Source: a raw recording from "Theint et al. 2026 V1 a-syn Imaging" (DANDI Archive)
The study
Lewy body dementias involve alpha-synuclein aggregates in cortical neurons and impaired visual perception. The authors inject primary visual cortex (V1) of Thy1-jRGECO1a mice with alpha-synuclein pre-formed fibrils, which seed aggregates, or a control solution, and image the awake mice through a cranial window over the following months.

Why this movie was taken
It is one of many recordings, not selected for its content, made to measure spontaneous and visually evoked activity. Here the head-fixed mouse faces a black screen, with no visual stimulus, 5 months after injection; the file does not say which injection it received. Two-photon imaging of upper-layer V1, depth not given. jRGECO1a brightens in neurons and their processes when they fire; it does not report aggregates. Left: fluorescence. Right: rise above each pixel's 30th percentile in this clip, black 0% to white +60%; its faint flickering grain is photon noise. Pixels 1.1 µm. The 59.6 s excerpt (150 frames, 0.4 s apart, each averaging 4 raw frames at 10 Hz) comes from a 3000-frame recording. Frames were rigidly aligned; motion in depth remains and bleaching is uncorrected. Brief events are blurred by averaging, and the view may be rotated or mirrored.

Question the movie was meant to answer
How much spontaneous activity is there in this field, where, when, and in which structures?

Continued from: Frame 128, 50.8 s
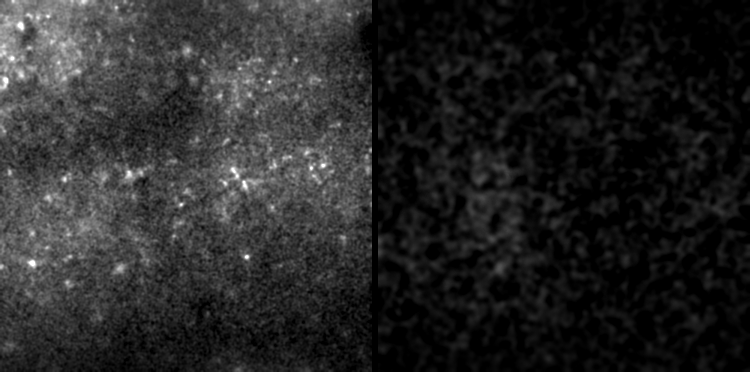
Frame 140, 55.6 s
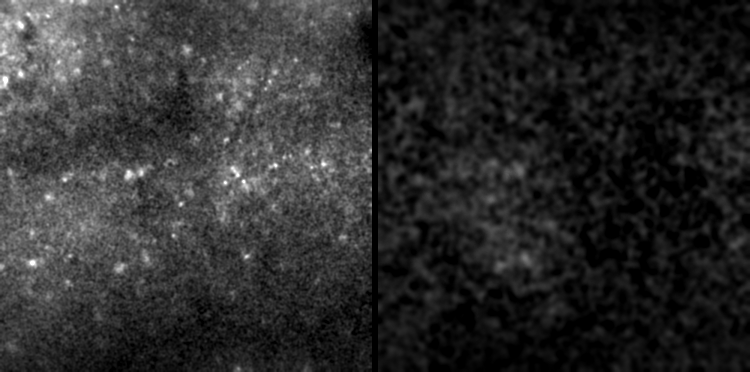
The left-of-centre neuron fires a strong burst at 52.8 s, its second strongest event. It is near rest at 52.4 s, reaches the top of the scale within 0.4 s, falls to about half by 53.2 s and is back near rest by 54.0 s. The fast rise and quick decay fit a short volley of spikes followed by normal calcium clearance. The compact body, about 9 by 11 µm, lights without a clear process.

Just before it, a compact spot at the outer side of the upper cluster rises modestly at 52.0–52.4 s and is gone by 52.8 s. This is the same spot that lit at 45.6 s. It again starts slightly ahead of the left-of-centre neuron, but two such pairings could be chance.

Below that neuron, a compact structure already visible at rest stays faintly raised throughout. It has been raised for many seconds, so slow drift of the plane is more likely than firing. At 55.6 s a neighbouring structure joins it weakly.

Neuropil brightens over the whole field at 55.6 s, by 2–6%, most around and below the left-of-centre neuron. The puncta pattern is unchanged, so weak synaptic drive is at least as plausible as a depth shift, but no population event is clear.

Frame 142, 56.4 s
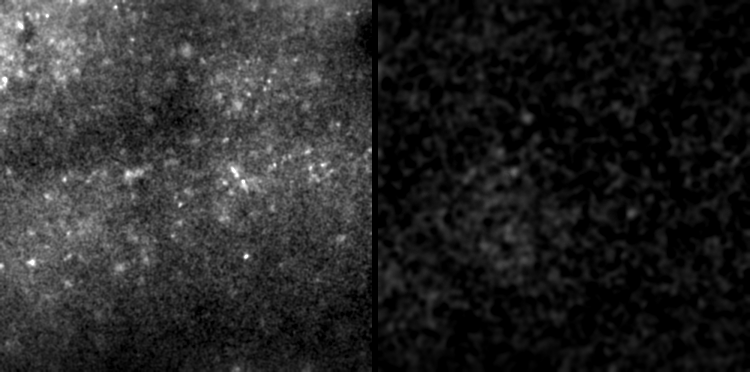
The neurons stay near silence, with only one weak rise that could be firing. A compact structure in the upper cluster, at the site of the neuron that burst earlier, brightens modestly at 56.0 s in both panels, to about 22%, and is mostly back by 56.4 s. A soft spot remains there in raw fluorescence, so the structure is still in the plane. One or a few spikes followed by calcium clearance would fit, but the signal is far below the strong bursts at 0.8, 15.2, 18.0 and 33.2 s.

A patch at the right margin rises and falls with it, and the whole field is about 2–5% brighter at 56.0 s, then dims by 56.4 s, most in the upper and right field. Weak common input could lift all three together. A blood-volume or illumination change could account for the broad part, and the puncta pattern gives no sign of a depth shift.

Below the left-of-centre neuron, the two compact structures stand out less at 56.4 s while diffuse neuropil signal persists, perhaps weak local drive or slow drift. Two tiny spots elsewhere at 56.4 s barely exceed noise.

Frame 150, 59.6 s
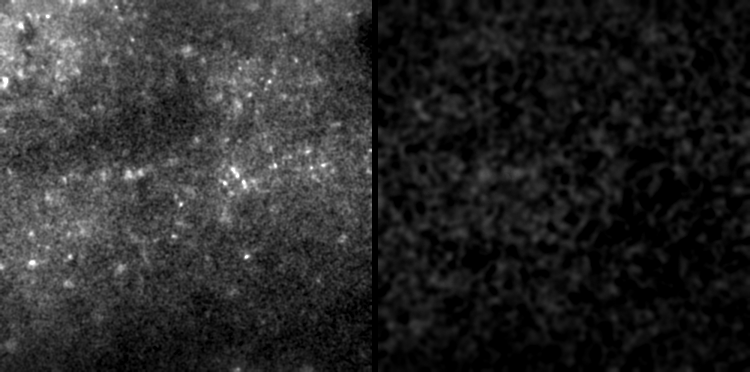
The neurons end the clip near silence, with no burst and one weak candidate event. The left-of-centre structure is slightly raised at 58.4–58.8 s, and at 59.2 s its short elongated extension brightens a little in both panels, leaving only a trace by 59.6 s. One or a few spikes could explain it, but a focus change could as well. The neuron in the upper cluster shows no clear transient.

Neuropil is low across the upper and right field at 56.8 and 57.6 s, partly recovers at 58.0 s, and is faintly raised by 59.2–59.6 s except at middle right. These changes are only a few percent, the puncta keep their pattern, and their cause cannot be told from this channel alone.

Over the minute, spontaneous activity is sparse. A few small somata or thick dendrites fire brief, mostly separate bursts: the upper-cluster structure most strongly at 0.8, 15.2, 18.0, 29.2 and 33.2 s, an upper-edge structure at 19.6 s, and the left-of-centre structure at 40.4 and 52.8 s. No population event is convincing. The field does not dim over the clip, so bleaching is unlikely to hide late signals. Without a known injection or a comparison animal, this sparseness cannot be linked to alpha-synuclein.

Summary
Thy1-driven jRGECO1a reports calcium entering mainly pyramidal neurons when they spike, then dims as pumps and buffers clear it. Without a visual stimulus, firing here must come from ongoing cortical and thalamic drive or behavioural state. Most of the tissue stayed quiet. A compact structure in the upper cluster, about 9 by 13 µm and probably a small soma or obliquely cut dendrite, burst strongly at 0.8, 15.2, 18.0, 29.2 and 33.2 s and less at 23.2 and 25.2 s. After 34 s it gave only weak signals, the clearest at 56.0 s. An upper-edge structure fired at other times, most strongly at 19.6 s. A left-of-centre structure, lit weakly with thin processes at 24.4–25.6 s, burst at 40.0–40.8, 45.6 and 52.8 s. Weaker brief signals came from two separate sites outside the upper cluster (40.0 s; 45.6 and 52.0 s) and from the left border (34.8 and 48.8–49.2 s). Bursts lost roughly half to two-thirds of their signal in 0.4 s, as expected for this sensor. The whole field also brightened repeatedly by 2–6%, usually without any change in the puncta pattern.

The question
The movie answers partly. Spontaneous activity is sparse: three compact structures of about soma or thick-dendrite size produce most convincing events, in the upper cluster, at the upper edge and left of centre, and they fire mostly at different times. The best evidence is at 0.8, 15.2, 18.0, 19.6, 23.2, 29.2, 33.2, 40.4, 45.6 and 52.8 s. Another spontaneous recording from the same mouse at the same age holds about three times as many local peaks by the same criterion, so the sparseness may belong to this field or depth rather than to the animal. The broad brightenings (for example 31.6, 38.0–39.6, 42.8 and 55.6–56.0 s) may be weak neuropil activity, but blood volume or illumination could also cause them, so no population event is convincing. Clear tissue movement occurred near 12.8–14.8 and at 37.2 s. Cell identity, spike counts and true amplitudes remain uncertain because of depth motion, frame averaging, saturation of the scale and the percentile baseline. Nothing here links the sparseness to alpha-synuclein; in other work, fibril seeding raised spontaneous activity and synchrony in layer 2/3 (PMC8643497).

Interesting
1. The upper-cluster structure burst repeatedly until 33.2 s, then was nearly silent, although its resting brightness and the puncta around it did not change. Its drive or the animal's arousal probably changed, rather than the structure leaving the plane. Moderate confidence; test with the full 3000 frames, volumetric imaging and pupil or running records.

2. Tissue movement preceded or overlapped the burst that began at 14.4 s, and the movement at 37.2 s came just before the strongest field-wide brightening at 38.0–39.6 s. Arousal linked to movement may drive both single cells and neuropil. Low confidence, with few episodes; test with running, whisking and pupil records, and a calcium-independent fluorophore to remove depth and blood-volume effects.

3. Many bright puncta persisted without consistent calcium rises. They could be sensor trapped in lysosomes, as reported for these mice (PMC6181368), autofluorescent lipofuscin, or inactive processes cut in cross-section. Moderate confidence that they are not mainly active structures, low confidence in identity; test by emission spectra, LAMP1 staining with anti-RFP antibody, and phospho-synuclein staining of the same field, compared with control-injected mice.

